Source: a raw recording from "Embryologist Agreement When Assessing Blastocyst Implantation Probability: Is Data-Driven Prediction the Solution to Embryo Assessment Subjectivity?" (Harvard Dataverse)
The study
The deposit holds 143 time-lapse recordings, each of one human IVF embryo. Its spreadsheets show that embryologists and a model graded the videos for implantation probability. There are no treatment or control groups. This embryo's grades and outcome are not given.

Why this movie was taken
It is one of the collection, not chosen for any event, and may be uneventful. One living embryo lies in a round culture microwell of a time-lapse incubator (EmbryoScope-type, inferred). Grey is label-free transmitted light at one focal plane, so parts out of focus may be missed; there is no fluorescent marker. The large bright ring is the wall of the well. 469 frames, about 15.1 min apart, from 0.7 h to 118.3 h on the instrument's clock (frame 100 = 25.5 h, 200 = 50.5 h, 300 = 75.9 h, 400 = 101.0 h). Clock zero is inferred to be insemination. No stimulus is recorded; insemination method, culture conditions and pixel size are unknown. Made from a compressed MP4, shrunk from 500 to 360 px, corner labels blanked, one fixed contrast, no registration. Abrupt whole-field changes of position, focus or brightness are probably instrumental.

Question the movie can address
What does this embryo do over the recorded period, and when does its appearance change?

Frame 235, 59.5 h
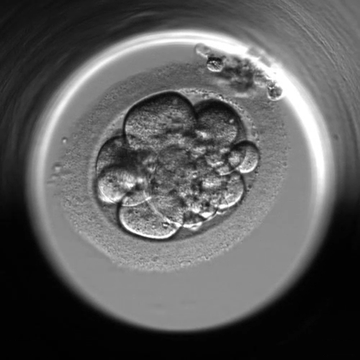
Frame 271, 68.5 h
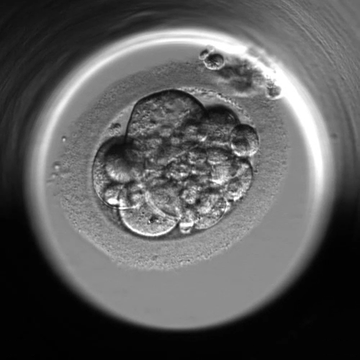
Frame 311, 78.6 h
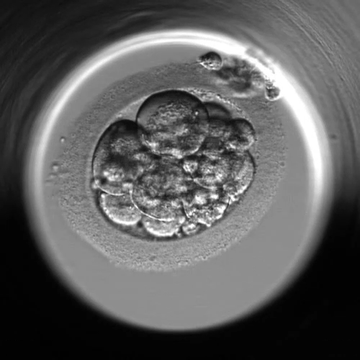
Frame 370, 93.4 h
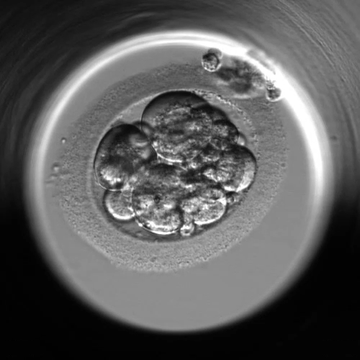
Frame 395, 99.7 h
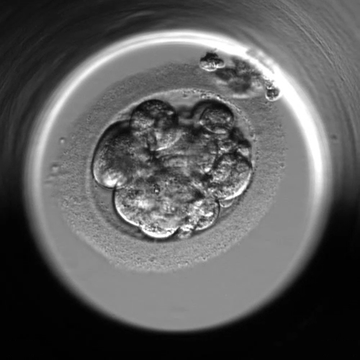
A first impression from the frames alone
The dome keeps a similar size through two supposed cleavage rounds, so it may cycle without completing cytokinesis. Seen: by eye the dome is about half the egg's diameter at 57.7, 67.8, 77.8 and 97.9 h, although remodelling at 65-70 and 87-90 h was read as cleavage. Its organelles gather inward, leaving a clear cap, and disperse again: cap at 71.1-81 h, mostly filled at 84.6 h, cap at 87.9-94.7 h, filled at 97.9 h. Established: equal division should cut daughter diameter by roughly a fifth, and human blastomeres can fail cytokinesis or re-fuse. Inference: this cell may run repeated cell cycles with failed or reversed cytokinesis, becoming binucleate or polyploid. This challenges the notes' preferred reading.

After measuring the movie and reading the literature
A large embryo cell that barely shrinks
In one irregularly dividing human embryo, the large cell outline at the top edge stays nearly the same size through two bursts of rearrangement and is then replaced by clearly smaller cells, but a single flat view without a nuclear marker cannot show whether that cell failed to divide or whether other cells overlapped it or took its place.

The tests that would decide this finding, nuclear counts, cell volume and unbroken lineage, could not be made or failed. One focal plane without a DNA label cannot supply the first two, and a refractile dot used for lineage was lost across the first burst. The cause is therefore untested, for one cell in one embryo.

What is seen is a large blastomere at the upper edge of an irregularly cleaving, fragmented embryo. Its outline keeps nearly the same size through 2 of 2 bursts of rearrangement. Equivalent diameter is 74.3 px just before the first burst (66-68 h), 69-70 px over 71-83 h, and about 72 px from then to 99 h. Across five fit settings the ratio is 0.92-0.94 at the first burst and 1.01-1.04 at the second, comparing f314-328 with f372-384; equal division predicts 0.79. The bursts are biological, since the zona stays still.

The controls are useful but imperfect. At 98-100 h the cell furrows and smaller cells of 45-49 px appear. Three of four settings found the 49 px cell at f395; the original prior read 70.4 px and missed it. Cleavages in two other movies gave ratios of about 0.72-0.85, with pairings by eye. Several other dome windows shift by up to 10 px or more with settings.

The organelle story is weaker. A clear cap appears abruptly at 68.8 h, is seen again around 87-91 h, and is gone by about 97 h. The texture index does not support refilling at 84.6 h.

At the first burst the cell rounds, distorts, and reappears narrower, with a broad out-of-focus body under its former left half and new lobes nearby. For the next hour the visible part is only 50-55 px tall. That favours a real division, unequal or stacked in depth. At the second burst the outline widens to about 100 px and returns, but overlapping contours are present and no regressing furrow was seen in either burst. Projection of overlapping cells could itself keep the silhouette constant.

I put real or unequal division with overlap at 0.55, failed cytokinesis at one or more bursts at 0.25 (both, 0.1), replacement at 0.15 and tracing alone at 0.05.

Failed cytokinesis would be a known kind of event. The nearest paper opened reports reverse cleavage in 25.9% of biopsied human blastocysts, repeated in some; others report 7% and absent cytokinesis. Only recurrence inside one tracked late cell would be new, and this movie does not show it. The dataset record is silent, and the source paper was not reachable.

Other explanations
(1) Failed or reversed cytokinesis at one or both bursts. For: size retained in 2 of 2 bursts; outline widens to about 100 px by eye at f347 and returns to about 80-85 px; burst spacing about 19 and 12 h is compatible with cell cycles. Against: 0 of 2 bursts show a furrow forming and regressing around one cell; no second nucleus resolved; overlapping contours at f345-352. Probability 0.25 for at least one burst, 0.1 for both. (2) Replacement: another cell occupies the dome site. For: whole-embryo rearrangement at both bursts and new contours at f345. Against at burst 1: a refractile dot lies in the dome before (f262-266) and after (f274-280), but it is lost at about f268-273 and a neighbour carries a similar dot. Probability 0.15. (3) Projection or tracing artefact as the whole cause: a single focal plane can merge overlapping cells into one outline, and one prior setting hid a real shrinkage; but three other settings found it, and drift or focus jumps do not coincide with the bursts. Probability 0.05 for tracing alone; projection overlap is included in the best explanation.

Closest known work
Nearest: PMC9356443 (opened): reverse cleavage = blastomere fusion and failed cytokinesis in human time-lapse; 25.9% of biopsied blastocysts, twice in 4.4-5.4% and three or more times in 0.6-1.3%. Same: the proposed phenomenon, including recurrence. Differs: described as refusion before 8 cells; recurrence counted per embryo. What is left as new is only recurrence inside one tracked day-3/4 cell, which this movie does not establish. PMC4074839 (opened): reverse cleavage 7%, multinucleation 25%, possibly from karyokinesis without cytokinesis; no size tracing of a blastomere. PMC5081708 (opened): fusion right after division and absent cytokinesis in abnormal human embryos; early cleavages. PMC6811537 (opened): mouse blastomeres made binucleate keep dividing, mostly bipolar; induced. PMC10772106 (opened): abnormal cleavage and excluded cells; context only.

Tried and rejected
Egg-volume normalisation: the zygote fit followed the wrong contour (also the main-movie panel of), so fractions of egg volume are discarded. Refractile dot as lineage marker: the peak jumps to edges and is lost across burst 1. Rim texture as organelle-cycle index: noisy, affected by focus and overlap, and negative for the 84.6 h refilling. Fit with the 37 px prior failed the f395 control; fit without prior failed in f360-370. Multipolar division at f395 from cells of 45-49 px: rejected, since a larger sister of about 65 px lies below by eye, so an unequal two-way split is enough. Literature searches on clear cytoplasm in blastomeres gave no match.

